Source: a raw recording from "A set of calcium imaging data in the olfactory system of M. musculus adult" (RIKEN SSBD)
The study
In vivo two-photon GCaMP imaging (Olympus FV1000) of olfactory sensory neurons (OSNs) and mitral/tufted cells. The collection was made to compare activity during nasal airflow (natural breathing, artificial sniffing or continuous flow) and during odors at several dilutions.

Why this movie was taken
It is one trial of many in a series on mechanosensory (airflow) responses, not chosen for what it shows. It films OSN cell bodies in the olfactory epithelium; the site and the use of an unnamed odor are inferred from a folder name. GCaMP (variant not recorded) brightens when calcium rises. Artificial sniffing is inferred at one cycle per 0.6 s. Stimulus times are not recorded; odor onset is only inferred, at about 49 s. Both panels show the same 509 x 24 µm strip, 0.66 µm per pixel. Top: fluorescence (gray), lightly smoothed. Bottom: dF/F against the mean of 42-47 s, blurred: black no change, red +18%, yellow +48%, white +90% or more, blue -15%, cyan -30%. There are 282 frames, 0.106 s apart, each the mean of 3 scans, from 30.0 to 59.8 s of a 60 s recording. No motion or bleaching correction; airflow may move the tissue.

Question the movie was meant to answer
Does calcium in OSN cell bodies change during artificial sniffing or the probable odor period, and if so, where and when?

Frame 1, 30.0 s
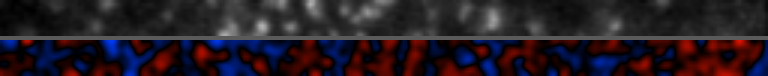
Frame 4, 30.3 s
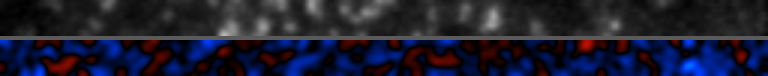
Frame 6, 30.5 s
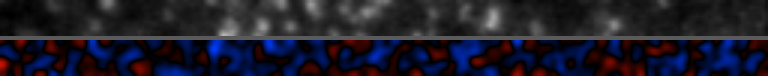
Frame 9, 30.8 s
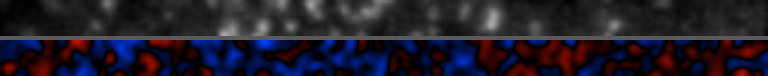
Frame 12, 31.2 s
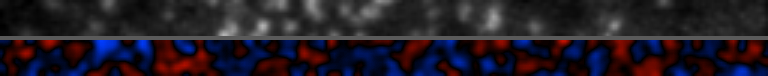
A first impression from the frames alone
The strongest later responder already shows a cell-centred, sniff-paced signal opposite in phase to the tissue. Seen: before 48.7 s this soma tends to gain when the strip dips (33.4, 37.6 and 43.6 s, where the gain is a column roughly the size and place of the cell) and to lose when the strip is high (36.8, 40.2, 44.4 s). The match is imperfect; at 42.7 s both gain. The notes read the opposite phase as rocking. Inference: at one fixed 0.6 s period, opposite phase is also what a delay of about 0.3 s would give, which slow somatic GCaMP could supply, so phase alone cannot exclude sniff-driven calcium in this cell. Established: some olfactory sensory neurons respond to air pressure as well as odor. A soma that moves into focus during dips remains the simpler explanation, and earlier notes saw paired gain and loss at its edges, which favours it.

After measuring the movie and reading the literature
Cell's sniff-paced flicker is probably tissue rocking
Before the smell arrives, one nerve cell in the mouse nose dims when the surrounding tissue brightens with each artificial sniff, but the flicker is an upside-down copy of the tissue's rather than a delayed one, so it is most likely the tissue moving in and out of focus.

What cannot be tested comes first. There is no calcium-insensitive channel, z-stack, second sniff rate or no-airflow trial, and all four movies show one field, so N is one cell. The cause below is inferred.

Olfactory sensory neurons can sense airflow as well as odor (established), so a soma that flickers with each sniff before odor deserves a check. The flicker is real. It opposes the tissue at six of six cited times and in 107 of 108 pre-odor cycles over four recordings. It amounts to 5.8 % of fluorescence, nine times noise.

The reader argued that opposite phase might be a 0.3 s calcium delay. That holds for the fundamental only. The tissue signal rises fast and falls slowly, so it has a second harmonic, which a half-cycle delay would bring back into register and an inversion would not. In the target it is inverted in four of four movies and nearer inversion than delay in 12 of 12 segments. It is not low-passed as a slow indicator would make it, and the cell falls fast and recovers slowly. This assumes that calcium would be driven with the tissue's waveform.

Across the field, 14 of 27 peaks ripple clearly: 12 in phase, two inverted, none between, as one shared displacement would give. The other inverted peak, x=225, hardly responds to odor but is cut by the strip edge. In the target the change is mostly whole-cell gain with about 0.2 um in-plane shift, suggesting axial motion.

Some measurements do not fit simple motion. Fractional ripple around the target fell slightly after odor in four of four movies, and it rose in two responders, x=432 and x=534. Mixing with background could explain this but was not tested. With five responders, whether antiphase goes with odor response cannot be told (Fisher p 0.34).

Processing is an unlikely source: gamma, native binning and single pixels give the same result, and the ripple starts at the same phase in every recording, as a triggered airflow device would make it. Clipping after odor does spoil the target's full-box amplitude.

So the observation is confirmed; the reader's preferred reading, rocking, is supported at about 90 %; and the delayed-calcium alternative is made unlikely for this one cell. A calcium part exactly in antiphase remains possible. The source paper could not be read. The nearest opened work on these somata, PMC9354957, corrects motion, and movement-made intensity change is a known problem. This is an ordinary artefact, useful as a warning for uncorrected traces.

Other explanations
(a) Sniff-driven calcium delayed by about 0.3 s (the reader's alternative): about 3 %. Against: second harmonic inverted in 4 of 4 movies, harmonics not low-passed. Caveat: the test assumes the calcium drive has the strip's waveform; an unrecorded drive of another shape is not excluded.

(b) Calcium suppressed by each airflow pulse: about 3 %. Inversion fits it. Against: the cell falls from near zero to -6.5 % in about 75 ms of phase and recovers slowly, the reverse of usual indicator kinetics; x=225, weakly odor-responsive, shares it (but could itself be airflow-sensitive).

(c) Lateral shift alone: about 3 %. A small shift exists, but the change is mostly one-signed over the soma.

(d) Noise, averaging, display or excerpting: about 1 %. Each frame averages 3 scans; the third harmonic is aliased to 4.43 Hz, but the first and second are below the 4.7 Hz limit. A heartbeat aliased to 1.67 Hz is unlikely: ripple starts at the same phase in 4 of 4 recordings (-68 to -59 deg), as for a triggered device. Smoothing and 3x enlargement can mix neighbours but cannot invert a whole soma. Gamma and native binning do not change the result. No pre-odor clipping. The post-odor clipping (about 14 % of target pixels) does produce the false full-box drop to 1.6 %.

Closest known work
Nearest opened: PMC9354957 (passages): OSN somata in vivo through thinned bone; some responses locked to natural respiration; motion corrected with NoRMCorre. Same cell type and kind of imaging; the passages do not describe an antiphase ripple. 
PMC7335155 (passages): OSN somata in vivo, motion-corrected; no antiphase ripple in the passages.
PMC7378796 (passages): sniff-locked OSN input signals and bulb cells; GCaMP6f lags spikes by 75-100 ms, much less than 300 ms.
PMC6597857 (passages): inhalation-linked suppression in bulb cells, including with clean air; different cell type.
PMC9518861 (passages): motion makes intensity changes hard to tell from neural signals; needs an activity-independent channel. Same general problem.
PMC8260259: not available.
Left as new: nothing biological; only the second-harmonic check on this one cell, whose novelty as a method was not searched.

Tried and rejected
Full-box ripple before vs after odor (5.8 to 1.6 %): unusable, about 14 % of target pixels clip after odor. Replaced by unclipped pixels, which include surrounding tissue. 
Two slow poles without delay fit the phases (190, 185, 183) but not the harmonic content (0.25 and 0.11). 
The third harmonic is aliased and does not separate the rivals. 
Response-antiphase independence: withdrawn as evidence, Fisher p 0.34 with 5 responders. 
x=600 as a second comparison soma: narrowed to a region, since the peak at x=614 is not clear. 
Post-odor second harmonics of x=432 and x=534 scatter over all phases, so they cannot decide what their later ripple is. 
Whether the target is two overlapping somata was not resolved (upper part rises about 3x, lower about 1.3x; both antiphase). 
Color panel not used for numbers.

